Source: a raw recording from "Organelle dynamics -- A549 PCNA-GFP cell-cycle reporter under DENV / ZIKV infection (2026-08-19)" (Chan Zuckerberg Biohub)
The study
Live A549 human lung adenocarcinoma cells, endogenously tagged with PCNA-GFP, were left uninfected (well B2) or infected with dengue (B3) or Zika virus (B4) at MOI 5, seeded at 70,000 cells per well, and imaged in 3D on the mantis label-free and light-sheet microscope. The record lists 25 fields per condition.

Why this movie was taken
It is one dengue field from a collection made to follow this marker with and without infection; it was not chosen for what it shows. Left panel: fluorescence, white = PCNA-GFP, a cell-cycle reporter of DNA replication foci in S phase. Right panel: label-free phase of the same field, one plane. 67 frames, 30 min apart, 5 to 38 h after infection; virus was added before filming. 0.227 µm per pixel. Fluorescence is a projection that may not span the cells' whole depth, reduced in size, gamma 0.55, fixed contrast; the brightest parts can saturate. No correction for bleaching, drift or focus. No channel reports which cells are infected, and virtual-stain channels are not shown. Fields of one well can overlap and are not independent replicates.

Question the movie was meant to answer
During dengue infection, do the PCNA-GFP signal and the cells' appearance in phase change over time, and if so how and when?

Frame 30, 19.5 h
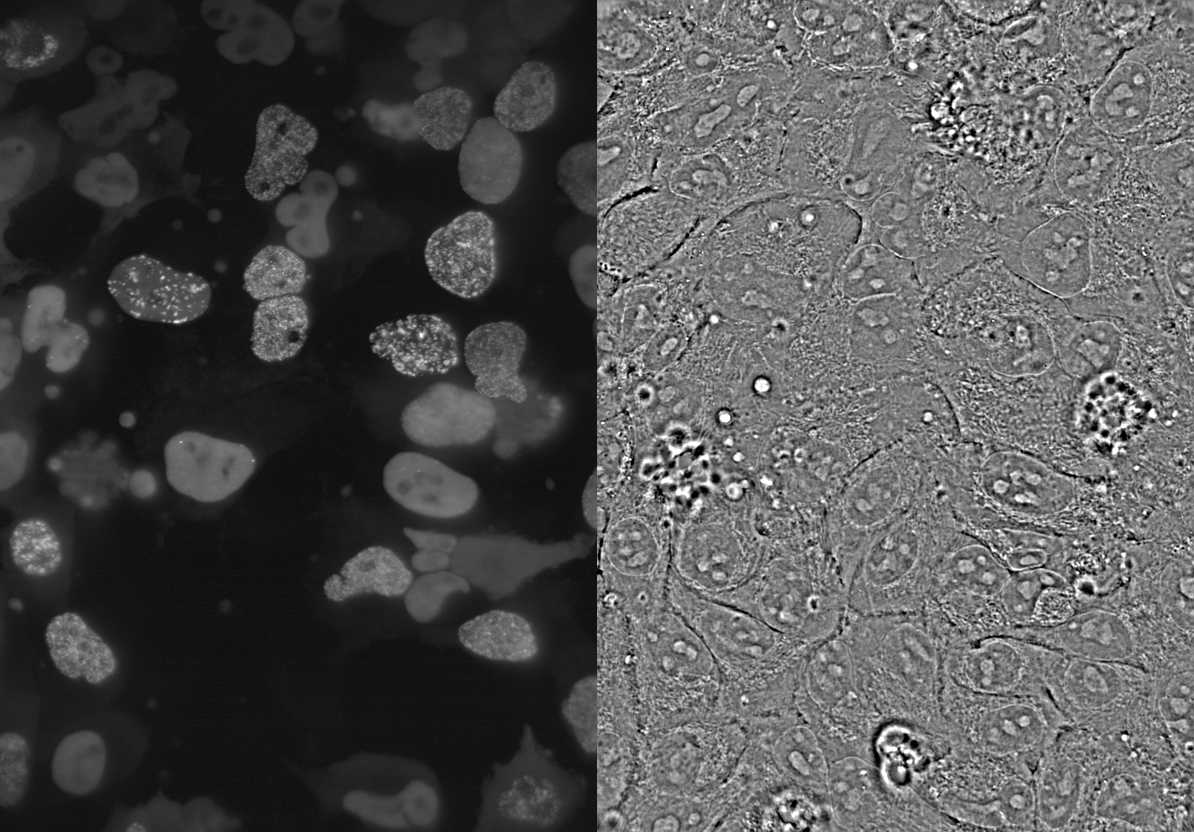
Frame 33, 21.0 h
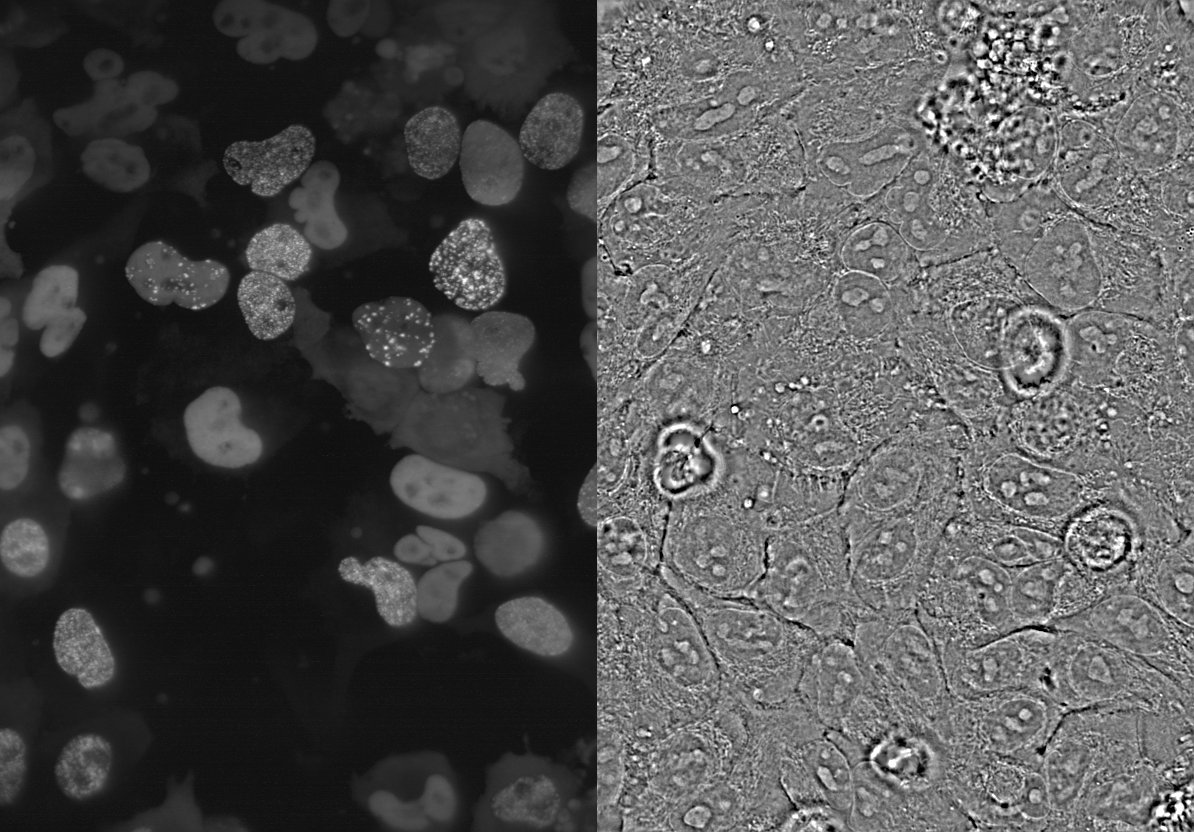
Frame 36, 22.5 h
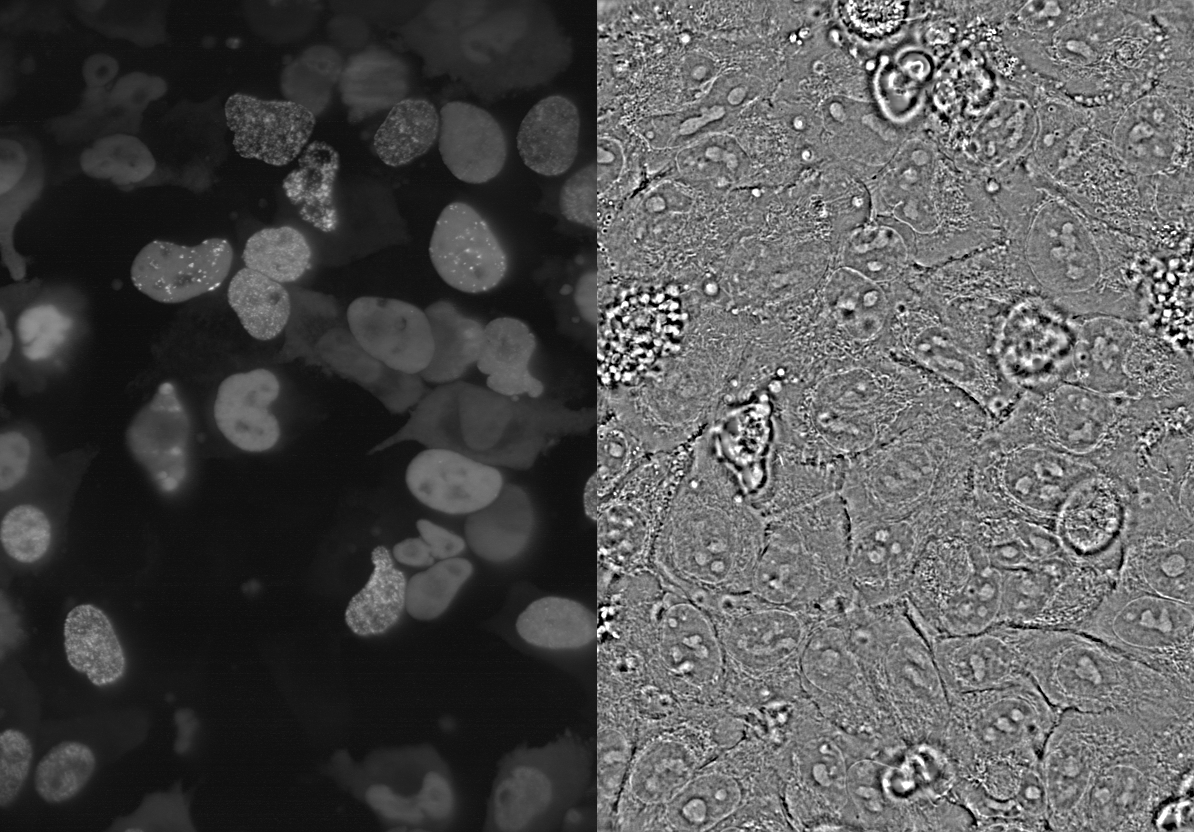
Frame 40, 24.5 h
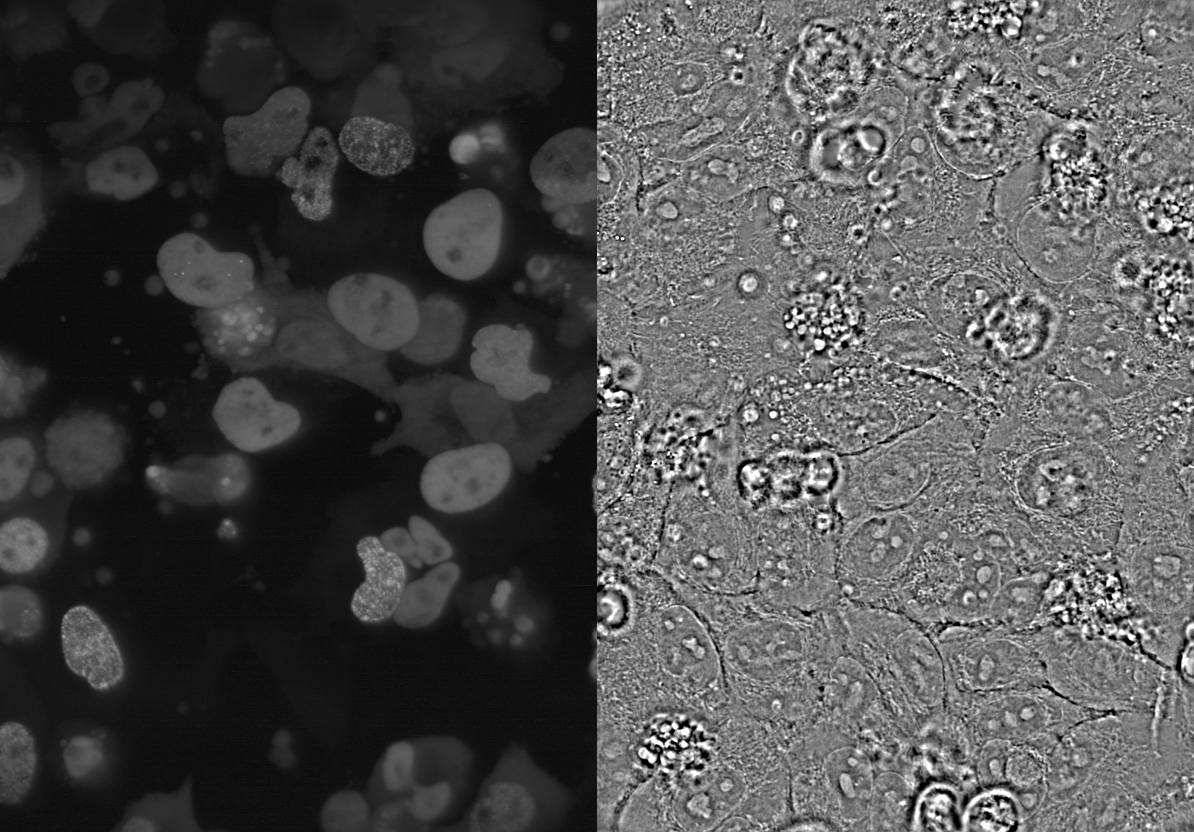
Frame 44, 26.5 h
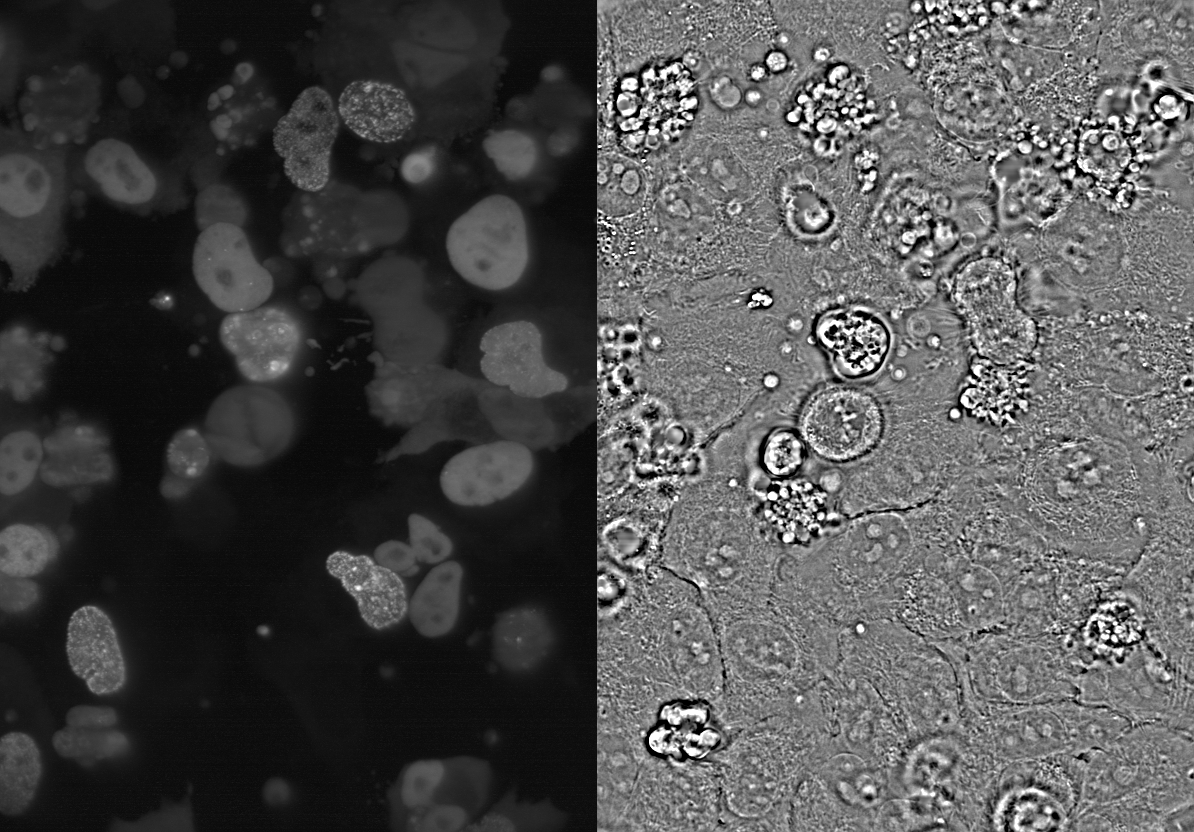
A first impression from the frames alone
A few PCNA foci persist for hours after the rest of replication ends, and the nucleus never divides. Seen: between 19.0 and 19.5 h this nucleus changes from many bright late-S foci to a PCNA-filled nucleoplasm holding scattered spots. The spots remain through 22.5 h, and a few tiny dots are still visible around 24.5 to 27.5 h. Neighbours that finish S phase nearby (for example 18.0 to 19.0 h) lose almost all foci within about an hour. This nucleus then stays smooth and undivided to 38 h. Known: PCNA unloads when replication and repair synthesis finish. Inference: a small set of late or damaged sites may still be synthesising DNA, or PCNA may be retained on chromatin, and this could hold the cell in G2. The notes record lingering foci and the missing division but do not link the two. One nucleus only.

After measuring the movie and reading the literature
One dengue-well nucleus was slow finishing DNA copying
In one of 41 nuclei caught at the end of DNA copying, from a dengue-exposed well, a few spots of the DNA-copying protein PCNA stayed lit for about four hours after most of it had let go, but neighbours that finished promptly also failed to divide, so the spots do not explain the missing division.

What could not be tested comes first: there is no EdU, damage stain, viral antigen or z-stack, so neither cause nor infection state is known, and with one tailed nucleus no relation between tail and G2 length can be measured.

PCNA gathers at sites of DNA copying and spreads through the nucleoplasm when copying ends. Usually that change is quick: bright late-S clumps, at most one half-hour frame with many spots over a filled nucleus, then smoothness. The nucleus picked by the first reader is an exception. Bulk PCNA is released between 19.0 and 19.5 h, but 22-36 spots persist to 23.0 h, holding 5-24% of nuclear signal over eight frames. They keep their positions (registered correlations 0.66-0.85, nulls 0.25-0.34). It is 1 of 41 sharp exits detected in six fields; the other 40 have at most one such frame. That count overstates rarity: the detector skips gradual exits, and one uninfected nucleus showed foci over a partly filled nucleoplasm for many hours before fading. Two more uninfected nuclei carried faint dots for at least 4 and about 10 h. Residual foci are therefore not specific to dengue.

The tail does not simply fade. The brightest spots dim until 22.0 h, more than double by 23.0 h and are nearly gone at 23.5 h. Other nuclei do not change, which excludes lamp or exposure. A depth-limited projection could still contribute: the nucleus's own diffuse signal rises about 15%, and the touching binucleate cell loses its texture in the same frames. The projection is unlikely to make the whole four-hour tail. The tiny later dots could not be matched to the earlier foci.

The simplest reading is that a few of the latest-replicating sites took hours to clear. Whether they were copying, stalled or merely retaining PCNA is open.

The proposed link to missing division came out against the finding. Both tail-free neighbours that I followed, released at frames 29 and 36, also stayed undivided for about 18 and 14.5 h before shrinking or dying. Two nuclei leaving S early in the movie entered mitosis within 1-2 h and one late one in about 3 h; four uninfected exits took about 2.5 to 7.5 h, two others were undivided at the movie's end.

The nearest work opened is PMC3447815, which uses the last focus to mark the end of S; residual replication in G2 under mild stress is in PMC9226383. The record has no paper. What is left as new is one nucleus, with no shown tie to the virus.

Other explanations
1. Infection-caused replication stress: about 10%. For: dengue well, 19-23 h, cells dying around it. Against: 1 of 22 dengue exits, 0 of 9 Zika, against 0 of 10 uninfected is no difference; neighbours exiting at frames 33 and 36 were quick; the infection state of this cell is unknown.
2. The tail causes the G2 hold: about 5%. Against: tail-free neighbours do not divide either; the strong foci are gone by frame 38 and about 14.5 h more pass without mitosis.
3. PCNA retention or repair without bulk synthesis: about 15%. Not separable with this marker, and a sub-case of the main explanation.
4. Projection or focus: about 5% for the whole tail, about 30% for at least part of the rebound. For: the touching binucleate cell loses its texture in the same frames and the target's nucleoplasm rises about 15%. Against: other nuclei unchanged while the brightest foci more than double.
5. Spots outside the nucleus: about 3%. They stay inside the outline and move with it; no z-stack to exclude it.

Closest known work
Nearest opened: PMC3447815 (passages), live endogenous-PCNA chromobody in HeLa. Late-S completion is scored as resolution of the last remaining focus; G2 is 129 +/- 15 min; foci do not move and their intensity generally decreases; low-dose hydroxyurea inhibits mid and late S foci. Same: fixed last foci mark the end of S. Differs: no long tail or rebound described in the passages read, no virus.
PMC9226383 (opened, passages): mild aphidicolin leaves DNA synthesis foci through G2 and delays mitosis. Same: few sites replicating after bulk S. Differs: drug, EdU, populations.
PMC12008674 (opened, passages): ongoing replication suppresses CDK1; G2 timed with a PCNA chromobody. Differs: no residual foci, no virus.
PMC4956615 (abstract only): PCNA retained into G2/M in Elg1-less yeast. Differs: yeast mutant.
PMC5464964 (not opened, abstract only): endogenous PCNA as a cell-cycle reporter.
Searches on dengue or flavivirus with cell cycle or replication stress returned nothing on PCNA foci in infected cells.
Left as new: only one described nucleus with an abrupt release, a 4 h tail and a possible rebound.

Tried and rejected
The first segmentation split late-S nuclei (target area 2390-2682 at frames 27-29 against 5101 at frame 30) and was replaced by one with grey closing. A search for runs of sparse foci mostly returned early or mid-S texture and was not used; its output was cut before the uninfected and Zika lists and the field-overlap test, so overlap between dengue fields is untested and the dengue counts may include a cell twice. Spot sums after frame 38 are contaminated by the dead neighbour. The coincidence of tail end with the neighbour's death (frame 38) is one event and not testable.

